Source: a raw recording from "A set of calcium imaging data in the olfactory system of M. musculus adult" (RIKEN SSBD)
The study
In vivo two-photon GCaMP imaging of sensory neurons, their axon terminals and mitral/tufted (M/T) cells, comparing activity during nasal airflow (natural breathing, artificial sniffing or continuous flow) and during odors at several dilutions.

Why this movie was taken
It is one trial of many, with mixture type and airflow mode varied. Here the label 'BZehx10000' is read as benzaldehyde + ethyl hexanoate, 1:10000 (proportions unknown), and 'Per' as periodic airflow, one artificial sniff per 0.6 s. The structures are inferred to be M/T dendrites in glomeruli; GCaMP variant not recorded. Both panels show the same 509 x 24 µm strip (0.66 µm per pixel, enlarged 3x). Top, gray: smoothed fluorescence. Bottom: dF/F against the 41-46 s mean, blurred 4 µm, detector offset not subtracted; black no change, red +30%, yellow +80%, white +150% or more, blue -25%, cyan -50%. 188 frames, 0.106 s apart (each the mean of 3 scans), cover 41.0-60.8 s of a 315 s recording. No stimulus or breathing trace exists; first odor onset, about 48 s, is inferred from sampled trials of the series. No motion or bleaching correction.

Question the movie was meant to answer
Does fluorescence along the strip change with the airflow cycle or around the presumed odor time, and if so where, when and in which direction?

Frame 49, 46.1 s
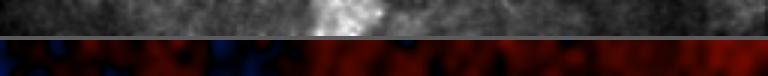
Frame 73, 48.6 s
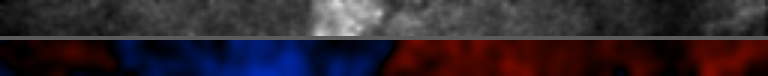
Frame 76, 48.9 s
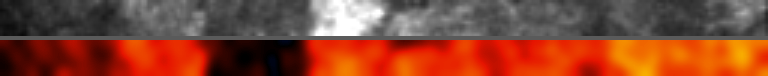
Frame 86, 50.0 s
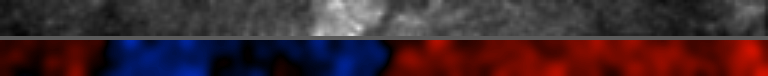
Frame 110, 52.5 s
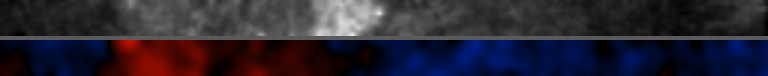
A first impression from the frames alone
A two-burst odor-like response that may not be made by sniffing. The flank peaks at 49.2 s (75–80%) and 49.7 s (about 65%), dropping to about 30% between, and the bright glomerulus peaks at 49.0 and 49.6 s. Both pairs are about five frames apart, so 0.5 and 0.6 s cannot be separated here. The earlier comparison found the double rise at the same time under continuous airflow, where the 0.6 s rhythm is absent. Sniff gating is therefore not required. Possible sources are pulsed delivery, a shared recurrent burst in the bulb, or arrival of two mixture components at different times. A burst interval close to the sniff period would be notable if it is intrinsic.

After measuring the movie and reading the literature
Double odor burst probably follows the stimulus clock
In all three recordings opened (one odor presentation each), five imaged regions of one mouse olfactory bulb strip brighten twice about 0.6 seconds apart, with similar timing in puffed and steady nasal airflow; pulsed odor delivery is the likeliest reason but was not measured.

The decisive test, an odor or flow trace at the nose, does not exist, so the cause is inferred. What is seen is a double brightening at the presumed odor time in 15 of 15 region-by-movie traces: five responsive regions, three movies, one presentation each. Finer bins give 26 of 26, 27 of 28 and 26 of 26. In the main movie the flank reaches 73% at 49.15 s, falls to 29% and returns to 60% at 49.7 s. Motion, repeated frames and clipping do not explain it.

In the two periodic trials nothing special is needed. The sniff rhythm fitted outside the odor window predicts flank peaks at 49.15 and 49.75 s; they fall at 49.15 and 49.71 s. The odor apparently spans about two sniffs. In the bright glomerulus and patch 1 the second rise is no larger than an ordinary sniff cycle. Sniff-locked responses that change after the first sniff are known.

The continuous-flow trial is a single presentation and the weakest part. It lacks the 0.6 s rhythm before odor: 1-5% of power in the sniff band, against 59-84% in the main movie. An ongoing sniff rhythm therefore is not required for a second peak, seen in five of five regions. But only two of five second rises exceed every other rise in that trial; the bright glomerulus and far edge are within its spontaneous range. Burst times differ from the main movie by at most 0.06 s in four regions and 0.09 s in the far edge, with the interval slightly longer in four of five. Spontaneous intervals are typically 0.85-1.16 s, though the lower quartile reaches 0.64 s in two regions. I estimate that such a match to the sniff clock could arise by chance about one time in six.

The two periodic files share sniff phase relative to recording start, consistent with a common equipment clock, and the dataset notes allow pulsed odor under continuous flow. Two clock-timed inputs are thus the most economical cause, about 70%. The nearest paper opened shows mitral and tufted cells encoding 2 Hz odor pulses. If the odor was pulsed, nothing biological remains new. An onset-plus-offset response or an intrinsic recurrent burst is not excluded. Separate component arrival is disfavored because every responsive region carries both bursts, although patch ratios vary between mixtures.

The source paper is probably Iwata et al. 2017 (inference) and could not be read. Verdict: the doublet is real in these three presentations; its cause is untested, probably the stimulus; low interest.

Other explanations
- Intrinsic recurrent burst in the bulb (about 12%). For: no ongoing airflow rhythm seen; spontaneous intervals can be as short as 0.64 s. Against: typical spontaneous interval is slower; the match to the sniff clock would be accidental. Not excluded.
- One roughly 1 s odor step with onset and offset responses (about 12%). For: half-maximum window about 48.9-50.0 s in flanks in both modes. Against: must mimic about 0.6 s. Not excluded.
- Two mixture components arriving at different times (about 4%). Against: all 5 responsive regions carry both bursts in all 3 movies; flank second/first ratio is 0.82-0.84 (BZehx) and 0.81-0.85 (EHXbz), computed from a check. Patch 1's ratio does differ (0.33 vs 0.57), and bright 0.89 vs 0.79, so it is not fully excluded; proportions are unknown.
- Spontaneous event coinciding with the decay, continuous trial only: 3 of 5 regions are individually compatible; near-simultaneous second peaks in five regions make it less likely. Not assigned separately; included in the residual of about 2% with motion, focus, display and frame artefacts.
- Residual rhythmic sniffing in the continuous trial: no 0.6 s line at baseline; would have to start with the odor.

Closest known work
Nearest: PMC9145232 (opened, passages): mouse M/T cells encode odor-pulse frequency, including 2 Hz trains. Same: output follows externally pulsed odor at a close interval. Differs: electrophysiology, breathing animals, known pulses. Left as new: only that a doublet of similar timing appears in one continuous-flow presentation; if the odor was pulsed, nothing biological is new.
- PMC3027679 (opened, passages): continuous nasal airflow never imposed a slow LFP rhythm in rats; breathing-modulated flow did. Matches loss of the 0.6 s rhythm; rat, deodorized air.
- PMC4672005 (opened, passages): sniff-locked M/T odor responses change abruptly after the first sniff, resembling lower concentration. Matches the smaller second burst; awake spikes, natural sniffs.
- PMC7378796 (opened, passages): sniff-locking visible in GCaMP6f; explains the periodic case.
- PMC6597857 (opened): artificial-inhalation calcium dynamics; my search words found no doublet passage.
- PMC13330860 (opened, passages): human bulb theta aligned by a sniff; closest to the intrinsic reading, but human LFP.
- PMC8127944 (abstract only): plume dynamics structure M/T activity.

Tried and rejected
Could processing create it? Each frame averages 3 scans (0.106 s), the color panel is blurred 4 um and decoded from a compressed color scale, the detector offset is not subtracted, and only the first of six presentations is excerpted. Averaging can shift peaks by about a frame and lower amplitudes, and the blur can spread signal between neighbors, but none of these should split one transient into two. Excerpting leaves repeatability over presentations 2-6 unknown. The strip gives no laminar or cell-type evidence.
Gray-panel dF/F not used for amplitudes (gamma, offset, saturation). The first motion test crashed and was rerun with a control. A third bump near 50.15-50.2 s in the continuous trial (bright 8%, patch 2 6%, 2.2-2.9 SD) is not claimed: baseline events are of similar size. The larger relative second burst in the flanks under periodic flow (0.81-0.85 vs 0.56-0.69) rests on one continuous trial. Recalled Iwata methods were not used as evidence.

